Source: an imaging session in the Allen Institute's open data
# Visual cortex holds a motionless image, then keeps its negative

A striped pattern appears on a screen and stays there. Judged by its average activity, this mouse's primary visual cortex loses interest within a second. Cell by cell, it does not. If the bars are horizontal, about a fifth of the neurons go on signalling where the bright and dark ones lie for as long as the pattern remains. When the pattern is replaced, those neurons carry a faint inverted copy of it, underneath the new image, for at least 15 seconds. Both signals are more prominent below about 200 µm, and both continued after the mouse had given up its task. For vertical bars the code wanders, probably with the eyes.

## The circuit and the experiment

Primary visual cortex (V1) receives the retinal image through the thalamus, mainly in layer 4, and passes it up to layers 2 and 3. Its classical "simple" cells care about the orientation of bars and also their phase, meaning exactly where the bright and dark bars fall. "Complex" cells report orientation regardless of phase.

Here 4,064 neurons were imaged 9.5 times a second in one four-month-old female mouse, head-fixed on a running disc. They lay in eight planes, 40 to 316 µm deep, under a patch of V1 400 µm wide. Excitatory and inhibitory cells alike carried a calcium indicator, jGCaMP8s, targeted to the cell body. Activity is given as ΔF/F, the percentage change in a cell's fluorescence. The 40 µm plane had the sparse cells of layer 1. The planes at 79–159 µm probably lie in layer 2/3, and those at 198–277 µm probably reach into layer 4. Cell bodies were distinctly larger at 316 µm. These layer names are estimates.

The mouse was at an early stage of learning to lick for water when an image changes. For an hour a stationary grating switched between horizontal and vertical, 326 times, with no blank in between. Each stayed for a median of 8.8 s and at most 60 s, because licking too early postponed the switch. A lick within a second of a change was a hit and earned water, and 25 changes came with a free drop. Sham changes, in which nothing happened, measured guessing. Grey screens came before and after, and a short film ended the session.

Each orientation came in two versions, one rotated 180° from the other. I take these to be opposite phases, with bright and dark bars exchanged, and I name horizontal and vertical by the usual convention; the images themselves were not available. Phase was irrelevant to reward.

## A fifth of the cells hold the position of the bars

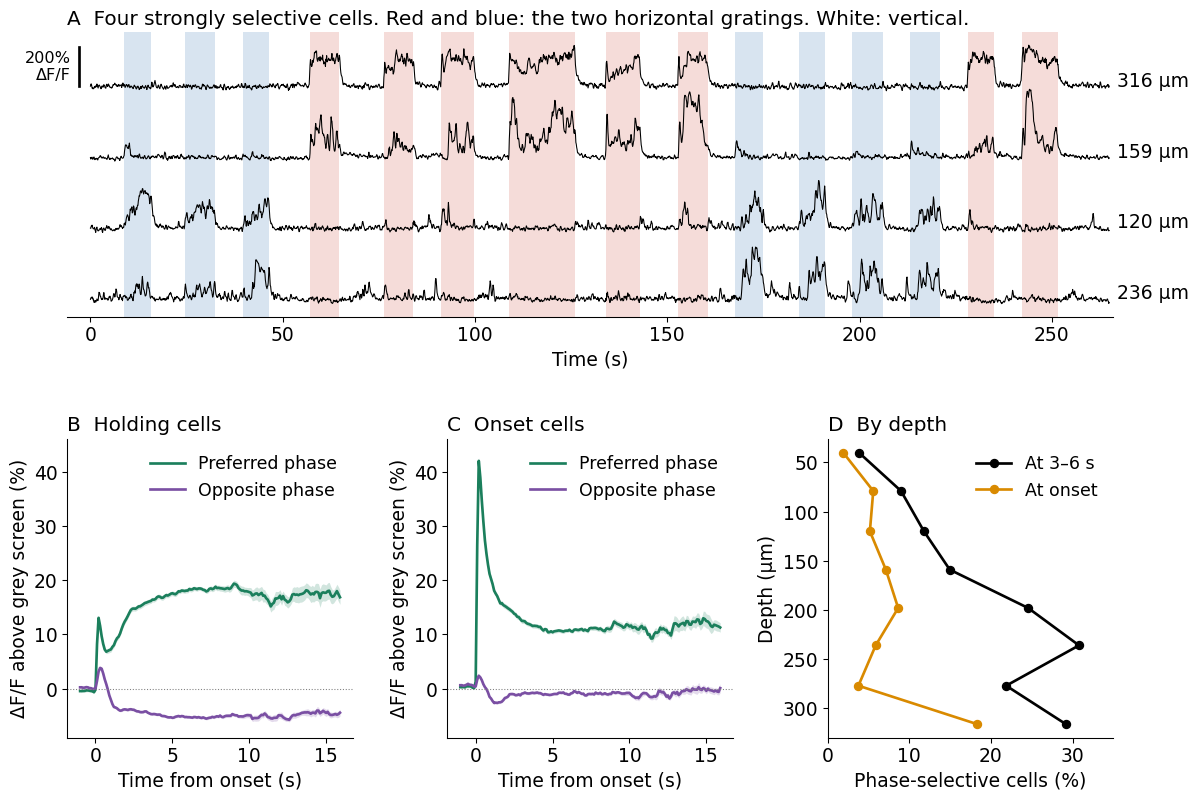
Each switch set off a burst that peaked within about 0.2 s, and 73% of cells joined it for at least one grating. Three to six seconds later, mean activity was only one percentage point above its level on a grey screen.

That quiet average hid a sharp division. Averaged over 3–6 s, 818 cells (20%) separated the two horizontal gratings by more than one standard deviation of their trial-to-trial variation. No cell did so when the grating labels were shifted in time. I call these holding cells. On trials not used to pick them, they sat 17 points of ΔF/F above the grey-screen level for their preferred phase and 5 points below it for the opposite phase (panel B). The strongest behaved almost like switches (panel A).

The signal built slowly, reaching a quarter of its full size at 0.5 s and three-quarters at 2 s. It then barely faded for many seconds. In the 21 presentations that lasted long enough, the gap between the phases was 20 points at 3–6 s and 21 points at 13–16 s. In the single minute-long presentation it fell from 21 to 12. A sluggish indicator cannot explain this persistence, since the gap halved within about 0.2 s of the grating's removal. The cells' preferences were also nearly the same with or without subtracting the glow of the surrounding tissue.

To this population, the two horizontal gratings were entirely different images. Their sustained activity patterns correlated at −0.05, no more than horizontal with vertical, whereas repeats of one grating correlated at 0.89.

Excitation by one phase and suppression by its opposite is the known push-pull behaviour of simple cells. The likely drive is thalamic input that keeps reporting local brightness, perhaps refreshed by tiny eye movements, although that alone would not explain the slow build-up.

## Early and late phase signals come largely from different cells

Most holding cells joined the burst, but the sustained pattern was not a weaker copy of it. In the first half second, 294 cells (7%) separated the horizontal phases by more than one standard deviation. So brief a sample is noisier, and at 5 s it picks out 10% of cells rather than 20%. The onset cells lost two-thirds of their signal within a few seconds, from 35 points to 12 (panel C). Of the 294, 110 were also holding cells with the same preference, a minority but well above the 30 expected by chance. Across all cells, early and late phase preferences correlated at just 0.29, although each was highly repeatable (0.94 and 0.98). The burst was also less specific: onset patterns for different gratings resembled each other, with correlations of 0.37 or more.

The two roles were distributed differently in depth (panel D). Holding cells made up 4% of cells at 40 µm, 12% at 79–159 µm and 26% at 198–277 µm. Onset cells stayed at 6% across those last two ranges. The deepest plane was rich in both, with 29% holding cells and 18% onset cells.

A plausible reading is that a switch briefly excites many cells before inhibition catches up, and that afterwards only cells whose inputs closely match the bars keep firing. Cells nearest the thalamic input would do this best. Part of the gradient is more general, however. The share of cells with highly repeatable responses to the film (correlation above 0.5) also rose, from 61% at 79 µm to 97% at 316 µm. Other work found that visual responsiveness nearly doubles from upper layer 2 to layer 4 (eNeuro 2020, PMC7092962).

## A vanished grating leaves its negative behind

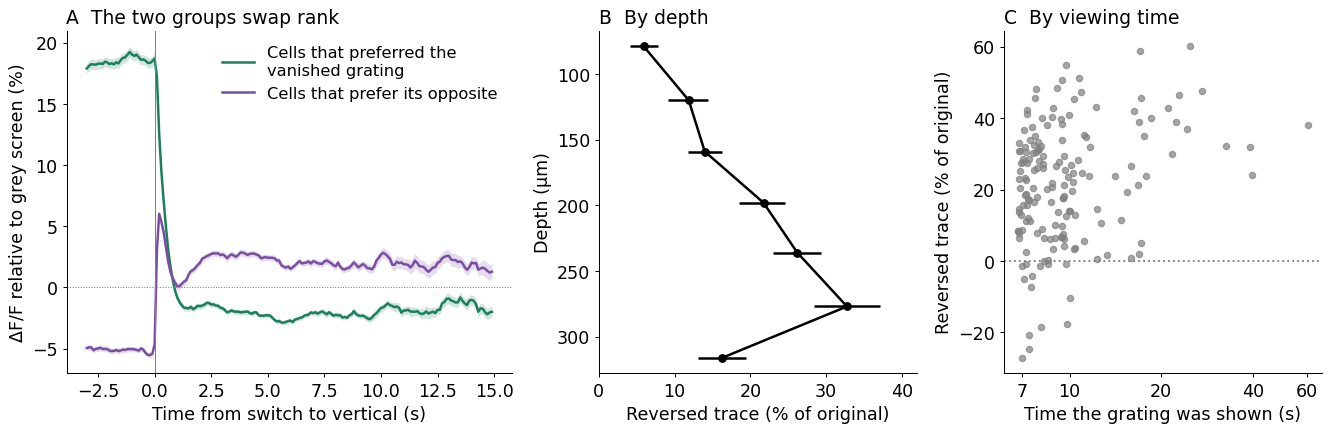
When a horizontal grating gave way to a vertical one, the holding cells swapped rank. After 0.8 s, the cells that had been driven fell below the cells that had been suppressed, and they stayed there (panel A). The population now leaned toward the opposite of the image it had just seen.

At 3–6 s this reversed trace was 22% as large as the original signal (95% interval 19–24%). It had the reversed sign after 147 of 162 switches. In the 33 cases where the vertical grating stayed long enough, the trace was still 17% at 12–15 s. It grew modestly with exposure, from 20% after gratings shown for less than 12 s to 29% after longer ones (panel C). It even outlasted the whole vertical interlude: the next horizontal grating evoked a phase signal 15% smaller if it repeated the previous phase than if it reversed it.

The trace was about as large in raw fluorescence, so it is not a by-product of estimating each cell's baseline. It appeared under both vertical gratings, and whether the mouse licked (24%) or ignored the change (21%).

Depth gives a hint about its source (panel B). Holding cells at 79–159 µm were driven about as strongly as those at 198–277 µm, yet their trace was 11% against 27%. At 316 µm it was 16%. A fatigue that simply scaled with each cell's calcium signal would not give this profile, though upper cells might hide part of their trace below the threshold for firing.

The trace has the properties of a negative afterimage. Retinal ganglion cells are known to rebound after prolonged stimulation, and whether cortex adds afterimages of its own is debated (Scientific Reports 2017, PMC5253736). My guess is that adaptation in the retina or thalamus is passed most faithfully to the input layer. Adaptation that differs between cortical layers could produce the same result, and nothing here shows that the mouse perceived an afterimage.

## The code for vertical bars slides around a ring

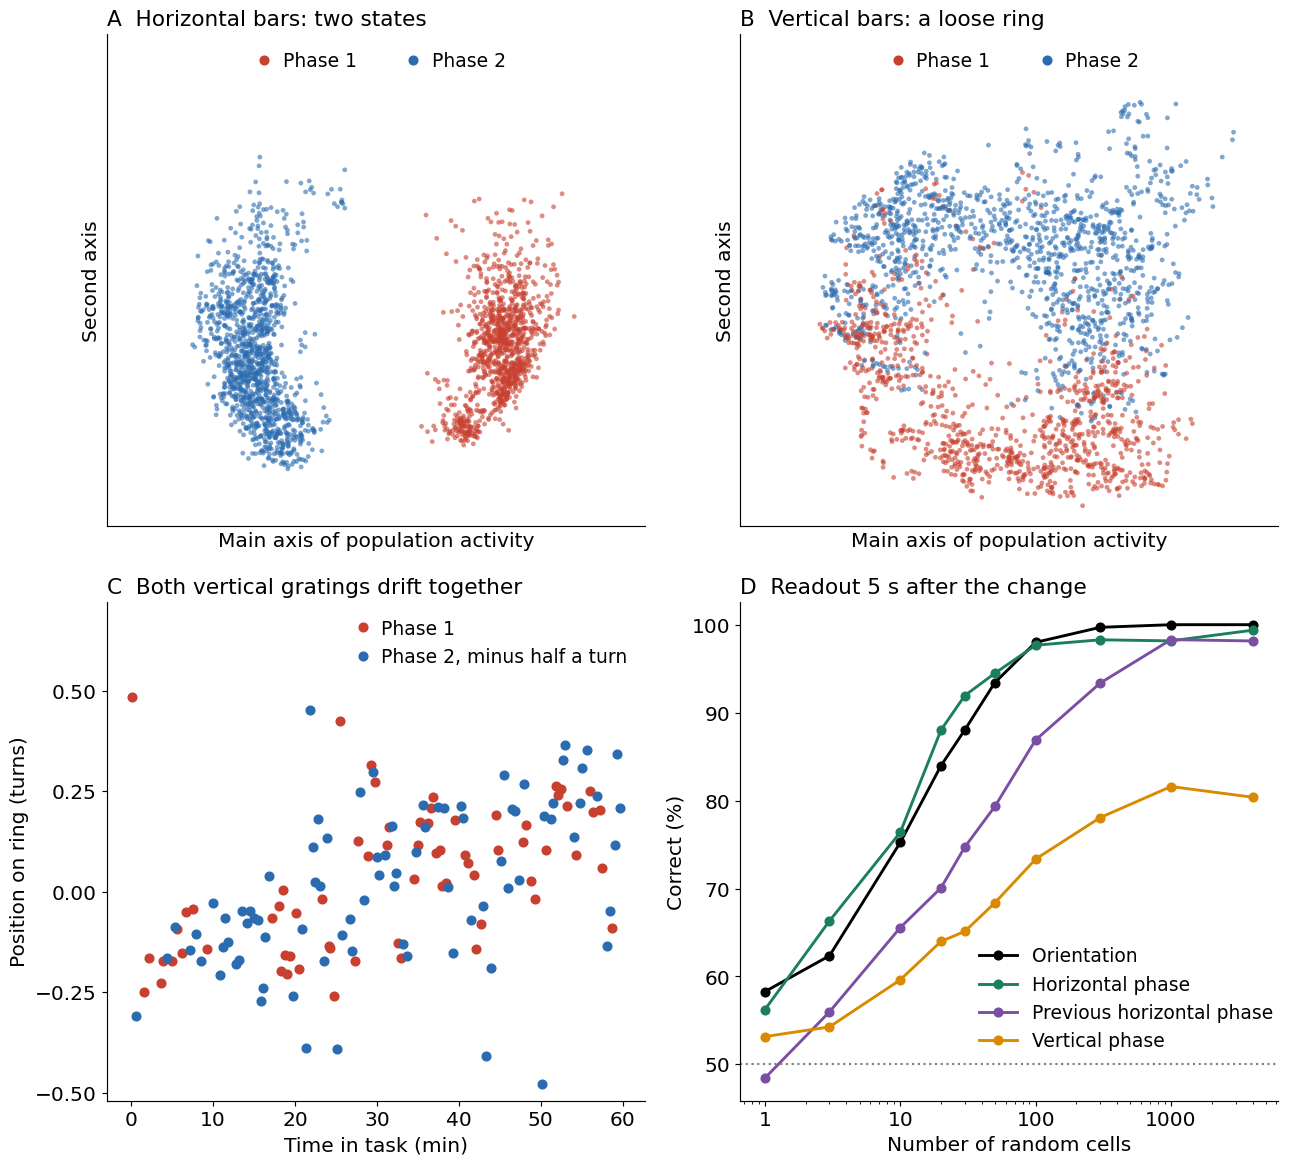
Vertical gratings seemed at first to break the rule. Over the whole hour only 1% of cells separated their two phases, against 20% for horizontal gratings. Within each third of the hour, 4–9% did.

The cells were far from indifferent. Horizontal gratings put the population into one of two distinct states (panel A). Vertical gratings spread it around a loose ring of states, so that an identical screen could evoke quite different patterns (panel B; the upper panels show moments of steady running). Two separate sets of imaging planes agreed on the position around this ring to a median of 5°, so the wandering was shared across the column. Activity along the ring's two axes had about a twelfth of the variance during horizontal gratings.

Over short times, position on the ring did follow phase. Successive vertical gratings landed a median of 41° apart when their phase was the same, and 142° apart when it was opposite. Over the hour, both gratings drifted together by a quarter to a third of a turn (panel C). A readout of phase learned in the first 22 minutes was therefore useless in the last 19 for vertical bars, at 51% correct. For horizontal bars it remained 100% correct. A general drift of tuning should have harmed both, and the focus moved by only about 2 µm. The mouse also ran faster as the hour went on, but most of the drift remained after allowing for speed.

The probable cause is gaze. A sideways eye movement slides vertical bars across a cell's receptive field but leaves horizontal bars almost unchanged. A repeating pattern, slid far enough, returns to where it began, which would give a ring. In head-fixed mice, 97% of saccades are roughly horizontal, and they average about 7° of visual angle (eNeuro 2023, PMC10506534). The hour-long drift would need the eye's resting position to creep as well. No eye or pupil measurements were available here, so this remains an inference. If it is right, these cells hold the image in the eye's coordinates, and what looks like an unstable code is a faithful report of a moving eye.

## Thirty cells report the present; hundreds report the past

Five seconds after a switch, 0.4 s of activity from 30 randomly chosen cells identified the orientation on 88% of held-out trials, and 100 cells reached 98% (panel D). The burst was less informative, giving 82% with 30 cells.

Horizontal phase, which earned the mouse nothing, was as easy to read: 92% with 30 cells and 98% with 100. Twenty cells gave 77% at 79 µm and 93% at 316 µm. Vertical phase levelled off near 80% even with every cell, as expected if all cells share the same error in gaze.

The vanished grating could be read too. Five seconds into a vertical grating, 100 cells identified the phase of the preceding horizontal one on 87% of trials, and 1,000 cells on 98%. Time-shifted labels never exceeded 59%. The trace is weak in each cell but spread over so many that the present and previous images are legible at once.

## The mouse stopped licking, but it did not stop seeing

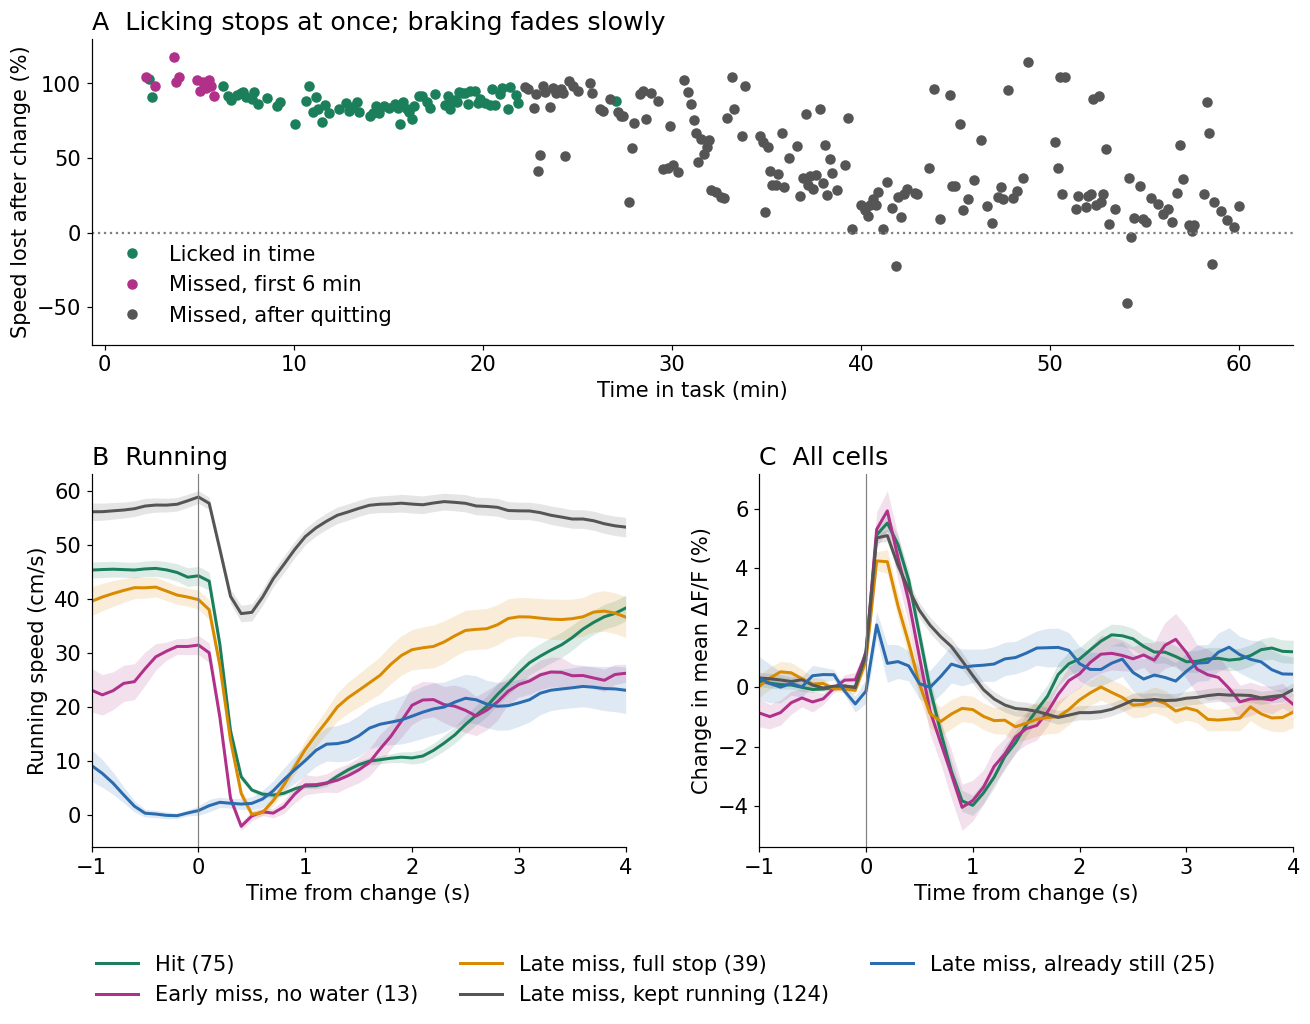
For six minutes the mouse licked often but at the wrong times, postponing the switch 90 times and missing 13 of 17 test changes. It then answered 75 changes in a row, with a median delay of 0.47 s. Premature licks continued, and it licked on 2 of 9 sham changes in that period. At minute 22, having received about 0.6 ml of water, it quit, and answered only 3 of the remaining 209 test changes. It left 15 of 20 free drops untouched for more than 10 s, which suggests that it had lost interest in water.

Its legs kept answering (panels A and B). On 79% of the 163 ignored changes that found it running, it lost more than a fifth of its speed, beginning about 0.13 s after the switch. It did so on only 2 of 25 sham changes. The braking faded slowly, from a median loss of about 80% in the first 13 minutes after quitting to 25% in the last 13. It may be a learned preparation to drink that outlived the wish to drink, or a startle that habituated.

V1 still announced the ignored changes, somewhat less strongly. With the mouse running, the burst averaged 4.8% ΔF/F on hits and 4.3% on misses. The mouse ran faster before misses, and at equal speed their burst was about a fifth smaller. The difference lay mainly in the upper four planes, and it cannot be separated from time in the session. A readout of orientation learned from the bursts on hits was correct on 197 of the 198 late misses without licking. The failure to lick therefore most likely arose downstream of V1.

About a second after a hit, mean activity dipped 3.5 points below its earlier level (panel C). On late misses with an equally abrupt stop it dipped only about 1 point. Yet the dip did not need water. The 13 unrewarded misses of the first six minutes produced one just as deep (3.4 points), even when the mouse had not yet licked. It then shrank with time, from 4.7 points on the first 20 hits of the run to 2.0 on the last 20. The dip thus belonged to changes early in the session, whatever their outcome. My guess is a suppression tied to an alert, expectant stop, which waned with thirst or novelty. Blinks or brain movement could also contribute.

## Running enlarges the burst but divides single cells

This mouse ran 83% of the time, at a median of 46 cm/s. On the 25 ignored changes that found it still, the average burst was only 1.2% ΔF/F, against 4.3% when it was running. Nineteen of these came within 4 s of a stop, and the six after longer rests gave 2.1%. Being still, or having just stopped, thus mattered more than giving up the task. The selective part of the response suffered less: the onset cells' phase signal fell from 36 to 27 points, and orientation was still read correctly on 24 of the 25 trials. The held signal was also about a third smaller at rest, though only seven presentations allowed that comparison.

Between switches, running was no uniform amplifier. During steady gratings, 20% of cells became more active with speed and 39% less, and mean activity was only slightly higher in running than at rest (6.2% against 5.6%). Cells suppressed by running outnumbered those excited about three to one at 120–198 µm, while the two kinds were nearly balanced at 236–277 µm. Cells tended to keep their sign on the grey screen (correlation across cells 0.58), so the effect does not need a pattern to look at. It was weak in single cells: only 2% correlated with speed beyond ±0.3. Even so, 100 cells predicted 42% of the variance in speed, and 1,000 cells 73%.

Locomotion is known to enlarge visual responses in both thalamus and V1 (Nature Communications 2018, PMC6242985), and to make V1 responses more sustained (Nature Communications 2024, PMC11289260). The mixed signs here may reflect arousal acting on excitatory and inhibitory cells together. Without the pupil, arousal and movement cannot be told apart.

## What this session leaves open

These results come from one patch of cortex in one mouse that rarely stood still. They show a sustained, phase-specific signal and a long reversed trace, both richer below about 200 µm. They do not show whether training shaped either. The two main explanations can be tested directly. Position on the ring should follow measured horizontal gaze, and the negative trace, if inherited, should already be present in thalamic axons.

